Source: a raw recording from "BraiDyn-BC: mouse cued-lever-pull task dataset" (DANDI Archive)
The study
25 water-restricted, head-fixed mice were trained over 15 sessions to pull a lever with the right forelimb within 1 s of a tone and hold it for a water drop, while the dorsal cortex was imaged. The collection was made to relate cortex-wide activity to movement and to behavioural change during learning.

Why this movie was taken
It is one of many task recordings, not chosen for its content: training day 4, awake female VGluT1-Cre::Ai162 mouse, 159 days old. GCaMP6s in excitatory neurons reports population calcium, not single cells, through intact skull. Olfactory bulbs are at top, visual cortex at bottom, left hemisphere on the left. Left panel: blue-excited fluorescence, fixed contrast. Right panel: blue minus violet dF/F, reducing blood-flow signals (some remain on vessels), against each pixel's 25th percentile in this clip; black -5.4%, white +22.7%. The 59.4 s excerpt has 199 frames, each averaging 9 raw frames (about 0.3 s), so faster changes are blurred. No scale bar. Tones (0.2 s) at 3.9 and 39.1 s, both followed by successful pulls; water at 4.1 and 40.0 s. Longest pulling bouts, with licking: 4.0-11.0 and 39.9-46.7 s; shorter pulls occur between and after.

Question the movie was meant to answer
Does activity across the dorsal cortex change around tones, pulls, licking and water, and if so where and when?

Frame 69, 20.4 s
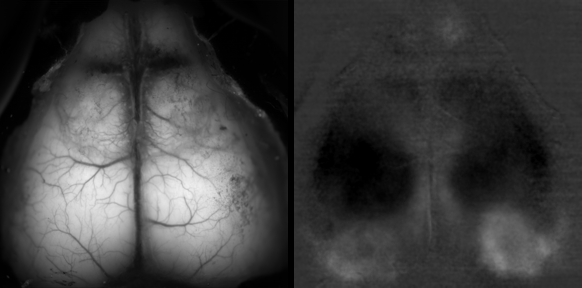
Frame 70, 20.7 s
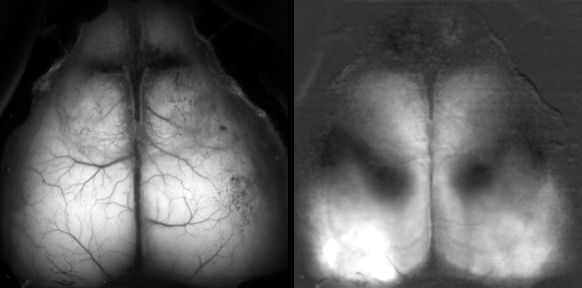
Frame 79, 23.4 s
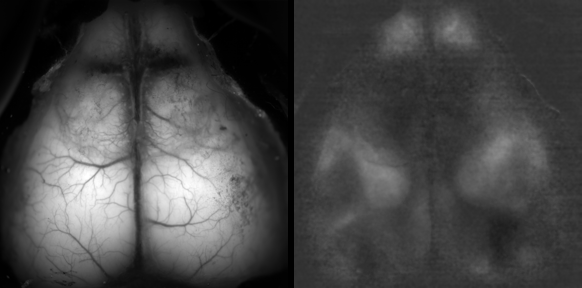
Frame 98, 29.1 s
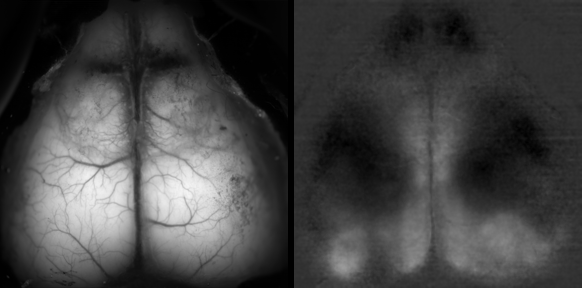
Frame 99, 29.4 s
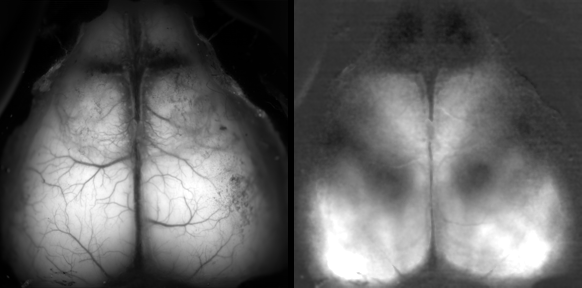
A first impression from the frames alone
Visual cortex activates as rings, sometimes on one side and filling inward. Seen: at 20.1 s the right visual area is a bright ring around a dim core, less hollow at 20.4 s and joined to a broad surge at 20.7 s. Weaker-centred patterns appear on the left at 25.2 and 39.0 s, and on both sides at 58.8-59.4 s. The notes treat low centres late in the clip, but not the one-sided ring and possible inward filling. Inference: higher visual areas leading, a peripheral-field representation in primary cortex activated first, or central inhibition. At 0.3 s per frame a travelling wave cannot be established.

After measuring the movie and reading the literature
Visual-cortex ring starts as a patch
In one event in one mouse working in the dark, a ring of activity in the right visual cortex grew out of a bright patch at its rear and outer edge over about half a second; it did not start as a rim that filled in towards its centre.

This rests on one event in one of six movies. Two decisive tests could not be run: raw 30 Hz frames for the order within 0.3 s, and eye video with a retinotopic map for the cause.

The first reader saw a one-sided ring in right visual cortex at about 20 s, thought it might fill inward, and grouped it with dim centres later. The ring is real, but its history differs.

Two frames earlier there is no ring. A compact patch appears at the posterolateral right visual area at 19.5 s (2.7%) and strengthens at 19.8 s (6.7%). At 20.1 s it falls to 4.2% while tissue medial and anterior to it brightens into a crescent. At 20.4 s the anterior gap closes. At 20.7 s both visual cortices surge. Uncorrected blue fluorescence shows the same order, so blood-flow correction does not make it. The mirrored left site fell by 1.8% when the patch fell by 2.5%, so the fall alone does not show activity moving away.

At 20.1 s the dim core is not enclosed beyond noise; at 20.4 s it is, by 0.6-1.0% against noise of 0.12-0.17%. Core-minus-rim then stays near -1%. One anterior site rose more than the rim, as did the closing gap beside it. General brightening and gap closure fit better than inward filling. A moving front and successive patches cannot be separated at 0.3 s per frame.

The event is right-dominant, not strictly one-sided; its mirror correlation (0.49-0.68) is like that of several other frames.

The later examples are different: the left core is a recurring hole, up to 4.7% deep, in broad surges. That tissue is responsive, reaching 22.1% at 20.7 s. Dim cores occur in all five other movies opened, rarely in one. I infer uneven recruitment of visual sub-regions, about 50% likely. Against it, patterns learned outside the event explain only 59% of the ring frames, and the paired spot component of this movie is not reproduced uniformly in others.

Imaging was in darkness with a light shield. Saccades can drive mouse V1 without retinal input, and arousal affects V1 and LM differently; neither was tested here.

The exact sequence was not found elsewhere, but five loose detector hits in four movies were not viewed. One other movie of the same mouse has a one-sided ring. The passages read of the source paper do not report rings. The nearest paper opened describes drug-induced focal events spreading in V1. What remains is a corrected description of a single case, of modest interest.

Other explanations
(a) Rim-first activation filling inward, or higher areas leading: about 10%. Against: the first active site is a compact patch that later forms one side of the ring; core-minus-rim does not shrink at (240,218). For: 4.8% rise at (225,228). Lag maps show small lags (main 5th to 95th percentile -0.05 to +0.07 s) but cannot test one rare event. Raw 30 Hz frames needed.
(b) A travelling front from the patch: about 20%. For: crescent rises 3.0-3.8% as the patch drops 2.5%. Against: much of that drop is shared with the mirrored left site; one event, three frames; successive separate patches look the same.
(c) Visual input or eye movement (leaked light, saccade, eyelid): about 20%, overlapping with the best explanation. For: saccades drive mouse V1 even with the retina silenced (PMC9534749). Against: darkness and light shield. Not testable here.
(d) Central inhibition: cannot tell; only excitatory cells imaged.
(e) Blood flow, expression, display or baseline: under 5% for the patch-to-crescent order, as raw blue and frame differences show it. Clipping at -5.4% affects dark ground at f68, not the core or crescent; clipping at +22.7% touches the left surge rim at f70 and f99. The 0.3 s averaging could turn a fast wave, or separate patches, into this slow-looking order.
(f) Epileptiform GCaMP activity: about 3% for f66-69. Known events are nearly always bilateral and mainly anterior (PMC5604087). The authors report no sign of it. Large later surges not tested.

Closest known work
Nearest opened: PMC5550430 (passages): wide-field calcium in awake mouse V1 tied to retinotopy; drug-induced focal seizures start as standing waves and spread locally and to matching sites in higher areas. Same: local start then spread, same method. Differs: induced, much larger, no ring. Left as new: only the patch-crescent-ring order in one undrugged event in darkness.
PMC5883328 (passages): arousal first depolarises then hyperpolarises V1 and only hyperpolarises LM. Same: state affects neighbouring visual areas differently. Differs: voltage imaging, area averages, no rings.
PMC9534749 (passages): saccades trigger V1 responses without retinal input. Same: possible drive. Differs: spiking, no cortical pattern.
PMC5218535 (passages): eccentricity and area maps around V1; candidate borders only, no spontaneous activity.
PMC5604087 (passages): aberrant GCaMP6 events, nearly always bilateral.
PMC10015011 (search result only, a check, not opened): more local voltage waves in wakefulness in mouse cortex.

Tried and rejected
Inward filling by core-minus-rim, directional profiles and frame differences: not supported, with the one contrary site (225,228) reported. Phase-slope lag maps in six movies: no consistent rim-to-core order by eye; would not detect a single rare event. Closed-hole detector: finds visible holes (f131, f179, f198) but not a closed ring at f68. Its deepest right-side hits (f141-150) are suppressed cores in the pulling/licking bout and do not count as active rings. Sequence detector: tuned to the event, so no independent rate; five candidates elsewhere not viewed. Last two literature searches were refused, so absence from print is not established.

